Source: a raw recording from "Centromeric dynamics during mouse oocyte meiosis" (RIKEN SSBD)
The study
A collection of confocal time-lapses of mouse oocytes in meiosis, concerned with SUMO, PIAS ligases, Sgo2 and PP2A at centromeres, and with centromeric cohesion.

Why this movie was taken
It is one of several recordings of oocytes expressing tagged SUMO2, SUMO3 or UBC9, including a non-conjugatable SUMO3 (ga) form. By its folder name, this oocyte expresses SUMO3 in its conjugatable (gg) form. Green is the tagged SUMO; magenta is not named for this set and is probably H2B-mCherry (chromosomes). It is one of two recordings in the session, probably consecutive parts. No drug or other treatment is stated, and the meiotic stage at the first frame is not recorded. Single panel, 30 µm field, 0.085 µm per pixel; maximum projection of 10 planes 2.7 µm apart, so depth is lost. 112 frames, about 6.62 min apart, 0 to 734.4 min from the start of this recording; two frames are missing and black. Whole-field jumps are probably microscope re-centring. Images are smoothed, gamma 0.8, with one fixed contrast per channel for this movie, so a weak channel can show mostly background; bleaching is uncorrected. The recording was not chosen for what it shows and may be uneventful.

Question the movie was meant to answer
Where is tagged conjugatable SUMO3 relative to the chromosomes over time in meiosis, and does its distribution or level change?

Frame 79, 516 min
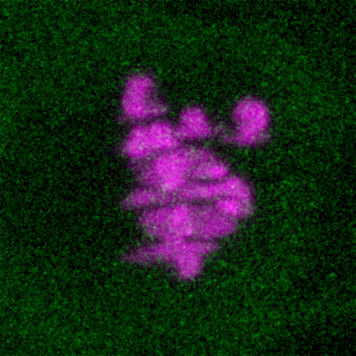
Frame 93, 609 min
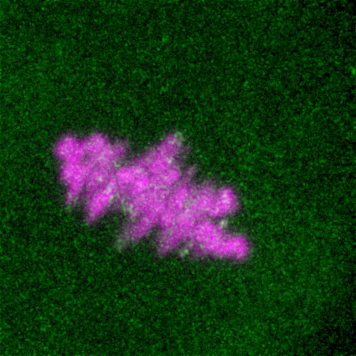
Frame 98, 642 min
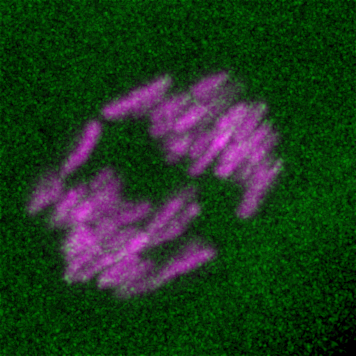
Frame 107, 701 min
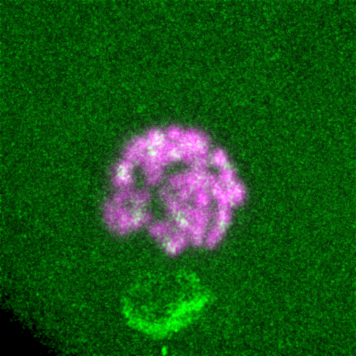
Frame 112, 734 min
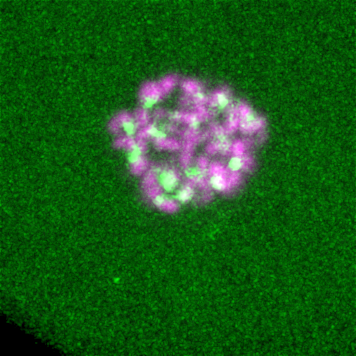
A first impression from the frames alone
A chromatin-free SUMO3 ring assembles after anaphase I, brightens on one side, then disappears. Frames: no SUMO3 gathers between the separating sets at 642-648 min. A faint arc appears at 675 min and is a clear crescent by 688 min. By 701-708 min it is an incomplete ring about 8 µm wide, brightest on the rim away from the retained dyads, and it is gone by 721 min. It carries no H2B signal. Inference: it is probably the midbody region or its cap, seen obliquely, with tagged SUMO3 concentrated there, perhaps as conjugates. The delay of roughly 30 min after separation argues against simple inheritance from the anaphase midzone and for recruitment as the furrow closes. The polar-body cortex is an alternative.

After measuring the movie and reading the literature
SUMO crescent marks the egg's late division site
About half an hour or more after a mouse egg cell begins to separate its chromosomes, the small protein tag SUMO gathered in a chromosome-free crescent or plate, probably where the polar body is being pinched off, in all four SUMO-expressing cells examined; what brings it there is untested.

The tests that would settle the cause are missing. There is no midbody or membrane marker, and the non-conjugatable SUMO3 movie opened stops before anaphase. What follows is about place and timing.

When a mouse oocyte finishes meiosis I it cuts off a small polar body. The first reader saw tagged SUMO3 form a chromatin-free ring at about that time. The object is real. In the main movie the sets part at frame 98 (642 min). A faint arc appears at frame 103, is clear at 105, reaches about twice the cytoplasmic display level and about 8 by 6 µm at 107-108, and is gone at 110. It has no more red than background, so it holds no chromosomes. It is a crescent in most frames and a broken ring in two.

Something similar forms in 4 of 4 SUMO-expressing oocytes, three with SUMO3 and one with SUMO2, first seen 33 to 46 min after anaphase. In 2 of 4 there is a landmark: a thread of lagging chromatin ends at the edge of the bright plate after furrowing, or the plate lies at the base of the polar-body-like lobe. These fit the division plane better than the outer polar-body cortex, although a projection could make separate objects seem to touch.

In 2 of 4 the convex bright side faces away from the retained chromosomes; those are proven to be the egg's in one. The oocyte midbody has a transient MKLP1 cap that bulges towards the polar body. That is a good lead, not an identification. The other two oocytes show a plate whose orientation I could not read. Loss was seen in 2 of 4, about 80-90 min after anaphase, but a third was still bright at 79 min, so loss is not at a fixed time and may partly be rotation out of the stack.

An early midzone signal is not focused, but diffuse ratios of up to 1.26 were measured in single SUMO frames, so a weak early pool is possible. Tagged UBC9 shows a weak patch in one oocyte. Local conjugation, trapping in a dense midbody and local translation all remain open.

SUMO in this region is not new: it is reported at somatic midbodies, and a review cites SUMO2/3 with PLK1 at the telophase midzone of mouse oocytes. Endogenous SUMO2/3 was seen only on chromosomes at anaphase I. What remains new, as far as I could search, is the live timing and delayed crescent shape in four oocytes; the source paper could not be read.

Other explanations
1, 2 and 4 are alternatives about place or nature; 3 and 5 concern mechanism or disappearance and can coexist with the midbody reading.
1. Polar-body cortex or actin cap (about 12%). For: a curved cup on the presumed polar-body side, and in 2 of 4 oocytes no independent landmark. Against: in L17 it is at the end of the chromatin bridge in the furrow region, and in L12 at the base of the lobe away from its outer cortex.
2. Nuclear-envelope-like or annulate-lamellae membrane (about 5%). For: rounded outline without chromatin. Against: not around chromatin, and one per oocyte in the part of the field seen.
3. General protein trapping or local translation in the dense midbody rather than SUMO conjugates (about 40% as the reason for the enrichment). For: oocyte midbodies are protein-dense and translationally active; tagged UBC9 has a weak patch (frames 57 and 60-62, up to 2.8 µm²), which local SUMOylation also predicts. Its identity as the midbody is itself unproven. Against: only weakly, the UBC9 patch is much smaller than the SUMO crescents, but displays differ in scaling. Deciding test, SUMO3ga or tag alone at telophase I: not available in the movie opened.
4. Autofluorescent debris, bleed-through or noise (under 3%). Bright puncta do occur near these cells. Against: no red signal, growth over about 35 min, 4 of 4 oocytes at a similar stage.
5. Disappearance is movement out of the 27 µm stack rather than loss (about 40% for the main movie). For: the object rotates and moves towards the chromosomes before vanishing, and L12 still has it at the same +79 min. Against: lost in the middle of the field in main and L19.

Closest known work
Nearest opened: PMC10654508 (passages): mouse oocyte midbody has an MKLP1/RACGAP ring with a transient cap pointing to the polar body, with nascent translation. Same: probable place, orientation where readable, transience. Differs: SUMO did not appear in the passages returned; MKLP1 marks the midzone from anaphase onset.
PMC6721559 (review, passages): cites Feitosa et al. 2018 for PLK1 colocalising with SUMO1 and SUMO2/3 at the spindle midzone in telophase of mouse meiosis, and Ribet 2017 for septin SUMOylation in cytokinesis. Same: SUMO2/3 in this region in mouse oocytes. Primary paper not opened, so it may already show the shape.
PMC7390632 (passages): SUMO accumulates at the midbody in cytokinesis; KIF4A SUMOylation aids abscission in human cells. Differs: mitotic cells.
PMC11496499 (passages): endogenous SUMO-2/3 in anaphase I mouse oocytes only on chromosomes, not at the midzone. Agrees with the lack of a focused early midzone signal; telophase not among the stages listed.
PMC4616058 (passages): SENP3 lies between separating chromosomes and spindle minus ends at anaphase-telophase I; not midbody SUMO.
PMC6679583 (abstract only): SUMO in C. elegans oocyte anaphase regulates central-spindle proteins; different species.
LEFT AS NEW: the live timing and the delayed crescent or plate shape of tagged SUMO2/3 in 4 oocytes.

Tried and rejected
A fixed threshold missed the faint frames 103-104 and parts of crescents near chromatin; a local background was used instead. Circle fitting underestimates size because it fits a thick arc, so bounding boxes are preferred. L12 and L17 crescents are 28-53% saturated in later frames, so their growth was not compared.
Midzone ratios, all reported: main 0.95, 1.13; L12 1.10, 0.99; L17 1.26, 0.92, 1.03; SUMO2 0.89, 0.90; UBC9 1.36, 1.14, 1.09. The values above 1 go against a strictly empty midzone; they are diffuse and did not persist in L12 or L17, but early weak SUMO in the midzone is not excluded. UBC9 was higher between the sets in all 3 frames measured.
No remnant could be followed after frame 110 because similar puncta are elsewhere in the field. SUMO3ga rejected as a negative control.
PROJECTION AND EXCERPTING: a maximum projection cannot create the signal in 4 oocytes, but it can overlap objects at different depths (the L17 bridge and plate may only appear to touch), turn a tilted disc into a crescent or ring, and, with 2.7 µm steps, blur its depth and thickness. Field shifts in f99-101 and black frames limit the onset times to about one or two frames.

